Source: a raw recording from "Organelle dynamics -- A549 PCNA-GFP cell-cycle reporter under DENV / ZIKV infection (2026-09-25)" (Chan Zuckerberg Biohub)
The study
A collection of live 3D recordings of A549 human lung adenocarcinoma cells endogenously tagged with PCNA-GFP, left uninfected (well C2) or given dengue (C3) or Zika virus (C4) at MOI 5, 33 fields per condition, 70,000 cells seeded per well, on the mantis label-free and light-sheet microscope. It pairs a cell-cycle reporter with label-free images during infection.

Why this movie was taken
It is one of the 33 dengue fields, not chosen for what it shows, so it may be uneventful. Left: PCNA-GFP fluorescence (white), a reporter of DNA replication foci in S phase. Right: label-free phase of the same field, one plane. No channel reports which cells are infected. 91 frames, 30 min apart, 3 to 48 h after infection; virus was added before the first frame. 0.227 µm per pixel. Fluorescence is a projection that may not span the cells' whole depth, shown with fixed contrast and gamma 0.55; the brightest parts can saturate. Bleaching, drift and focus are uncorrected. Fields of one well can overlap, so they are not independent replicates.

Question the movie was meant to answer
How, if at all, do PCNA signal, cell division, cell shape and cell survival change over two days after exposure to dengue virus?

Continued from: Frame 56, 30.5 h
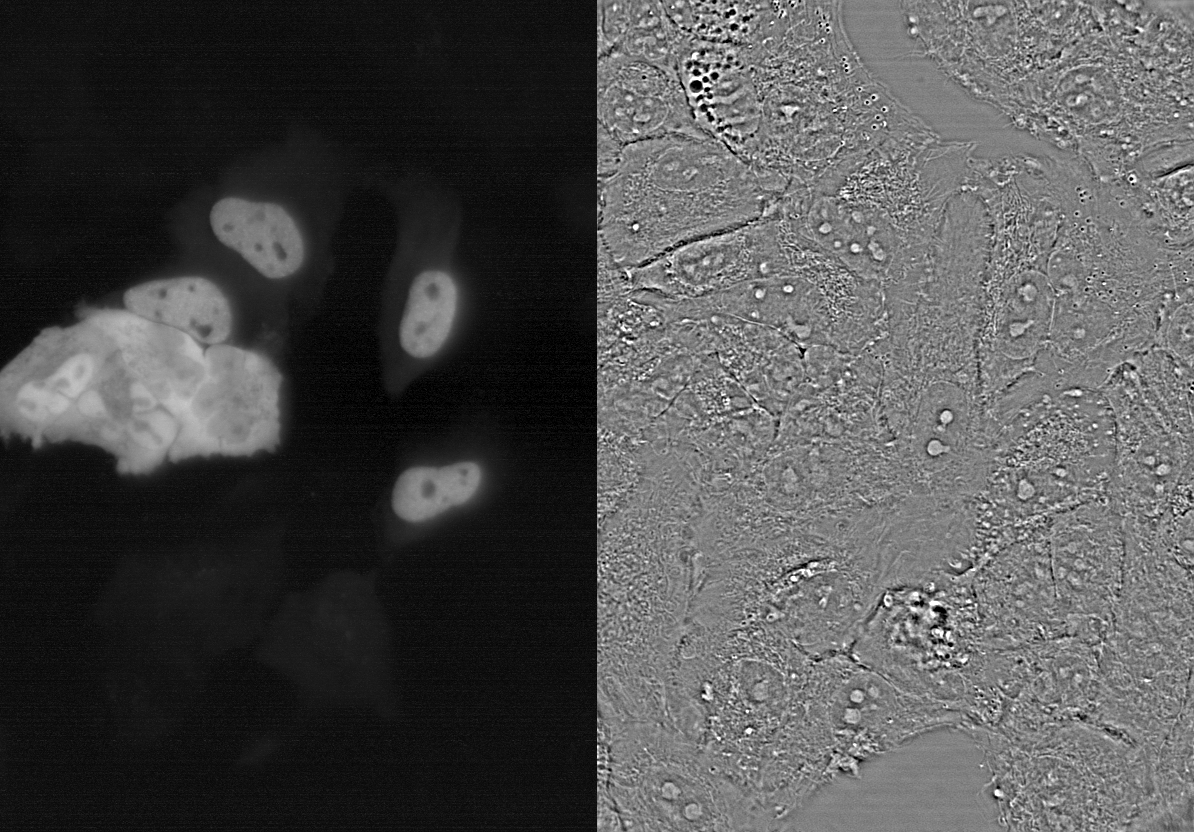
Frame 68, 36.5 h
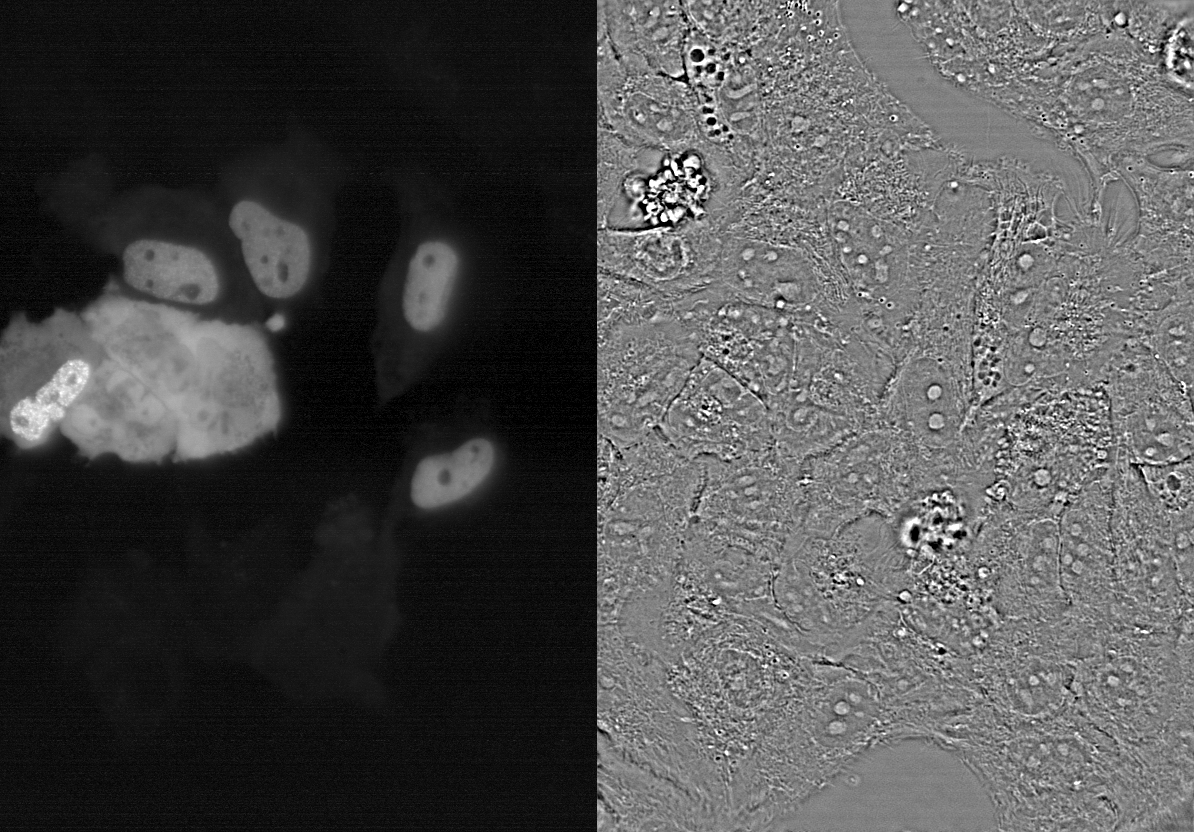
One abundant-PCNA daughter now resumes DNA replication, so its slow nuclear recovery did not bar it from S phase. Its lobed nucleus is smooth at 31.5 h and full of bright foci by 32 h, about 14 h after division, as its cytoplasm dims, consistent with PCNA being drawn onto chromatin. Its sister stays only faintly nuclear. The younger pair still lacks clearly PCNA-rich nuclei 11 h after division, so slow accumulation alone may not explain every cell.

None of the four stalled nuclei divides or regains a full S-phase pattern, one now some 13 h after losing its foci. One does take on a faint, fine mottle from about 31.5 to 35.5 h, far weaker than its earlier foci, which could be low-level synthesis or repair. This strengthens the case for arrest, without showing the stage or cause.

GFP-dim cells, however, are still dividing: one has two chromosome plates at 31 h, and two others contract at 31.5 h, become blebbing pairs at 32 h and respread by 32.5 h. Two more contract at 33.5 h and flatten by 34 h, with daughters unresolved. A blebbed, fragmented body appears by 34 h and persists, probably a second death, perhaps apoptotic. Another cell stays round for about 5 h, longer than this field's normal mitoses, suggesting mitotic delay or dying.

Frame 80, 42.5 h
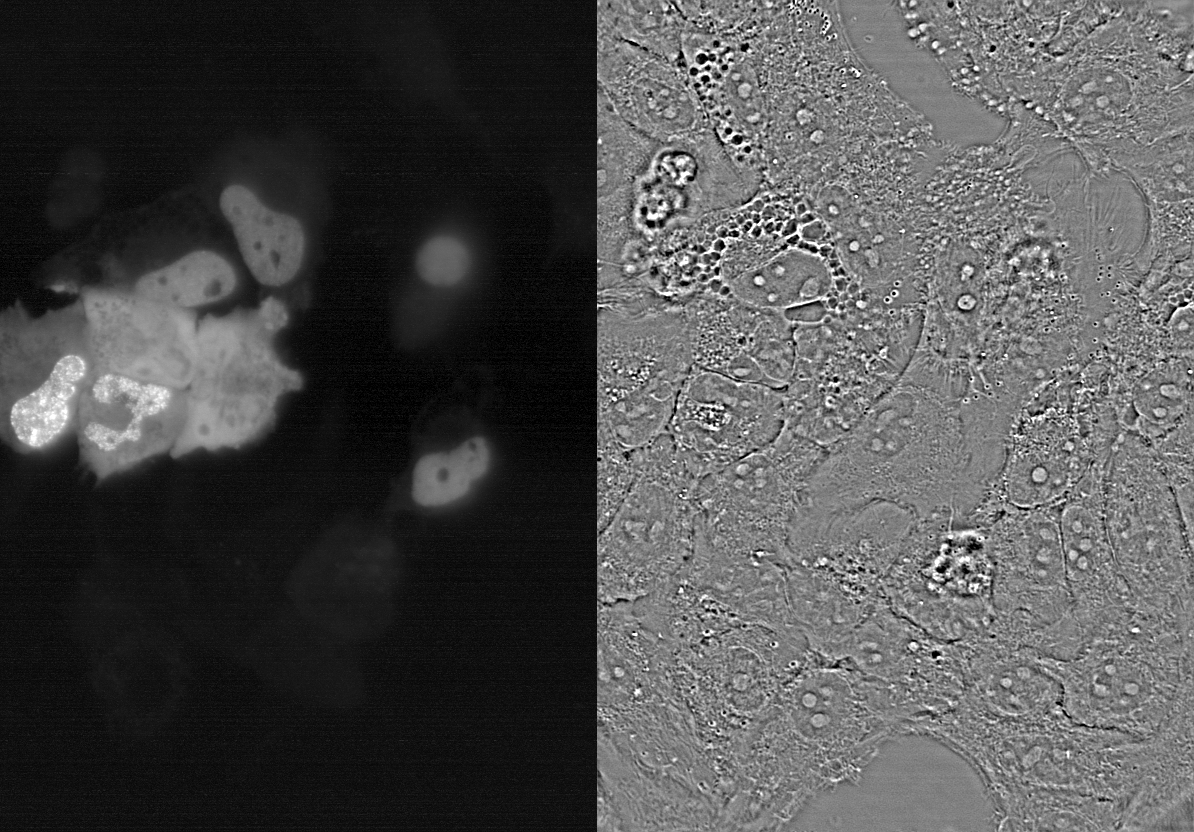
One of the four cells stalled after losing its replication foci now appears to be dying, while PCNA-rich cells nearby still begin DNA replication. The stalled cell narrows and fills with vacuoles by 37.5 to 39.5 h; its nucleus buckles at 40 h, then becomes a small sphere by 41 h as the cell collapses into a granular body. PCNA stays mostly nuclear, unlike in the earlier divisions, so this favours death over mitosis. The cell's PCNA signal halves meanwhile; the blur suggests the nucleus has lifted out of focus, which could account for part of that.

Another stalled cell develops foam-like vacuoles around an intact nucleus from about 40 h, and a third, sister of the dying cell, holds many vesicles. Shared history could link arrest and vacuolation; dengue-driven membrane stress is possible, but GFP-dim cells also vacuolate and infection is unmarked.

In the PCNA-rich sheet, a faint, lobed nucleus gains bright foci between 38.5 and 39 h and fills out as its cytoplasm dims, strengthening the link between S-phase entry and PCNA loading. It is probably the older sister. The first replicating nucleus retains foci after about 10 h; the remaining PCNA-rich cells stay largely diffuse.

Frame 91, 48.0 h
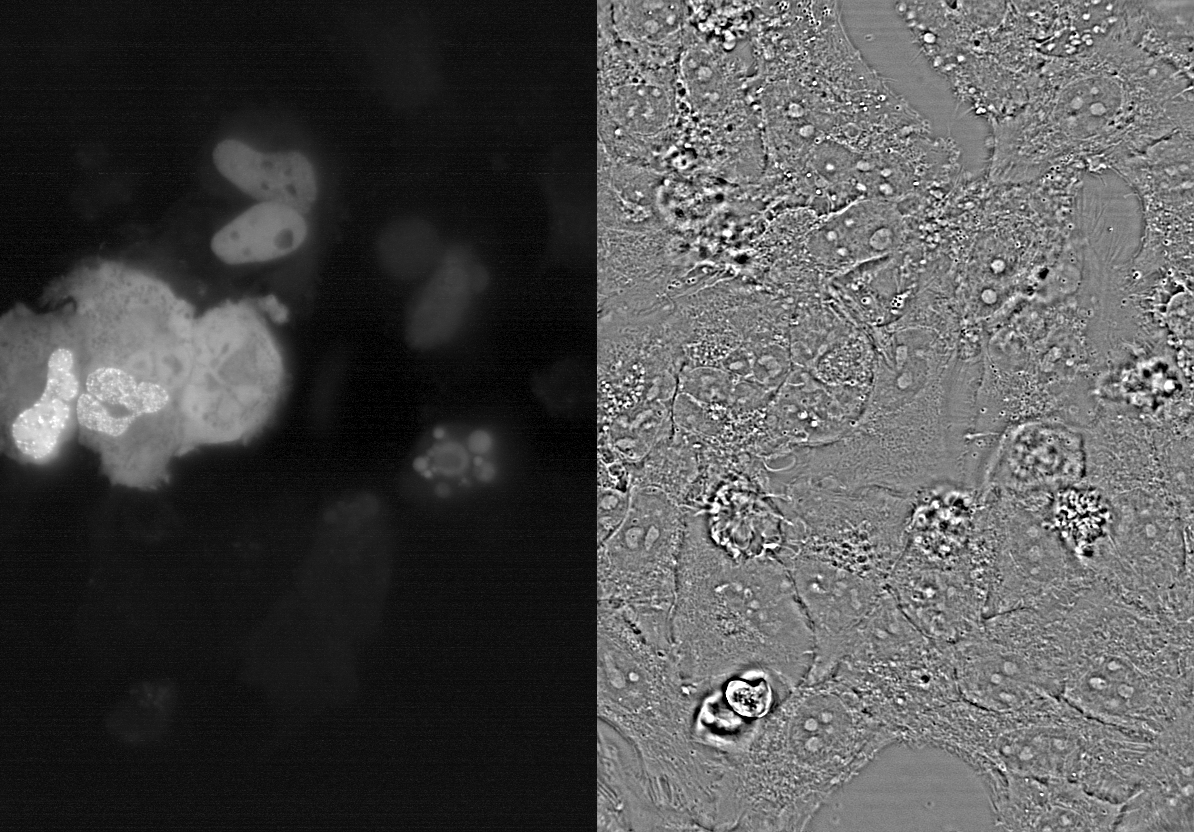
Cell death becomes the main event over these last hours, and it takes a second of the four stalled cells. The vesicle-filled cell keeps an intact PCNA-rich nucleus until 45 h. The nucleus shrinks at 45.5 h and by 46 h has broken into a cluster of PCNA-containing bodies, so a slow vacuolation ended in an abrupt collapse, most like apoptosis. In its sister, the earlier dying sphere, nuclear PCNA disperses through the cell body between 43 and 43.5 h while most of the total signal remains, so the nuclear barrier has probably failed.

The foam-filled stalled cell does the opposite: its vacuoles largely clear from around its intact nucleus by 48 h, so vacuolation need not lead to death.

A GFP-dim cell rounds by 44 h, then blebs into refractile fragments, and others contract into granular bodies. Uninfected fields filmed in parallel hold far fewer such bodies at this time, so the late cluster fits dengue damage, though one well per condition leaves light stress or crowding possible contributors.

Both PCNA-rich replicating nuclei keep foci, but they now differ. In the first, about 16 h into S phase, foci become coarser and sparser over a smooth background from 46.5 h, as in late replication; its parent took about 12 h. Its probable sister keeps dense foci. The younger pair remains mostly diffuse.

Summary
PCNA gathers at DNA replication sites in S phase and spreads evenly through the nucleus when synthesis ends, so these cells report their own cycle. Two replicating cells lost their foci at about 7.5 and 9 h and divided by 10 and 11.5 h. All four daughters showed new foci, starting between about 17 and 22 h, but for only about 1.5 to 6 h and without the coarse late pattern of their mothers. By about 26 h all four nuclei were nearly smooth, and none was seen to divide again. Two sisters died, one collapsing by 41.5 h and the other fragmenting by 46 h, while two cells remained intact at 48 h.

Two PCNA-rich neighbours with lobed nuclei behaved differently. They divided by 18 and 25.5 h, after S phases of roughly 12 and 16 h, and their daughters kept PCNA in the cytoplasm for many hours. Two lobed nuclei, the second probably the first one's sister, began replicating by 32 and 39 h and still held foci at 48 h.

GFP-dim cells divided until at least 32 h. Probable deaths began around 24 to 29.5 h and clustered after 40 h.

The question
The movie answers this partly: it shows what changed, but not whether dengue caused it. Replication and division continued through the first day, and GFP-dim cells still divided at 31 to 32 h. One group of four daughters stopped cycling from about 26 h, while PCNA-rich cells still entered S phase. Cells mostly stayed spread, but vacuolation increased in some by 39.5 to 42.5 h, and several collapsed or fragmented by 48 h. In three uninfected fields, cells stayed spread with few collapsed bodies, and daughters followed in two of them kept foci for about 10 to 14 h, passed through a late pattern and divided again at 30 to 35 h. A second dengue field also had a long-smooth nucleus that died and several deaths, although other cells there completed S phase and divided near 29 h. This contrast favours a dengue effect, yet there is one well per condition, infection is unmarked, few cells are readable by PCNA, and crowding or light exposure could contribute. The 13, 20, 36.5 and 48 h frames show the sequence best.

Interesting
1. Daughters stalled after a shortened or curtailed replication. Foci lasted about 1.5 h in one, 4 h in another and 6 h in the other two, no late foci followed, and in three nuclei PCNA stayed near newborn level, about half their mothers' before mitosis. A stop within S phase therefore fits better than a G2 arrest; in HeLa cells G2 normally lasts about 2 h (PMC3447815). I am confident of the failure to divide, less so of the stage. DNA content, EdU, γH2AX and cyclin B1 staining, compared with uninfected fields, would separate these.

2. Lobed, PCNA-rich cells had a long S phase and slow nuclear PCNA recovery. Uninfected daughters regained nuclear PCNA within an hour or two, but few had so much PCNA. Polyploidy, replication stress, excess PCNA or defective envelopes could explain this; foci appearing as cytoplasm dimmed favours chromatin loading. The pattern is clear, its cause uncertain. Lamin staining, an independent import reporter, DNA content and graded PCNA-GFP expression would test it.

3. Vacuolated stalled cells had different fates: two sisters died, while another cell's vacuoles largely cleared by 48 h. Vacuolation may be a reversible stress state; dengue is known to trigger an unfolded protein response in A549 cells (PMC2045667), but with so few cells confidence is low, and focus may contribute. Live ER, lysosome and lipid markers, a caspase reporter and later NS3 or dsRNA staining would help.

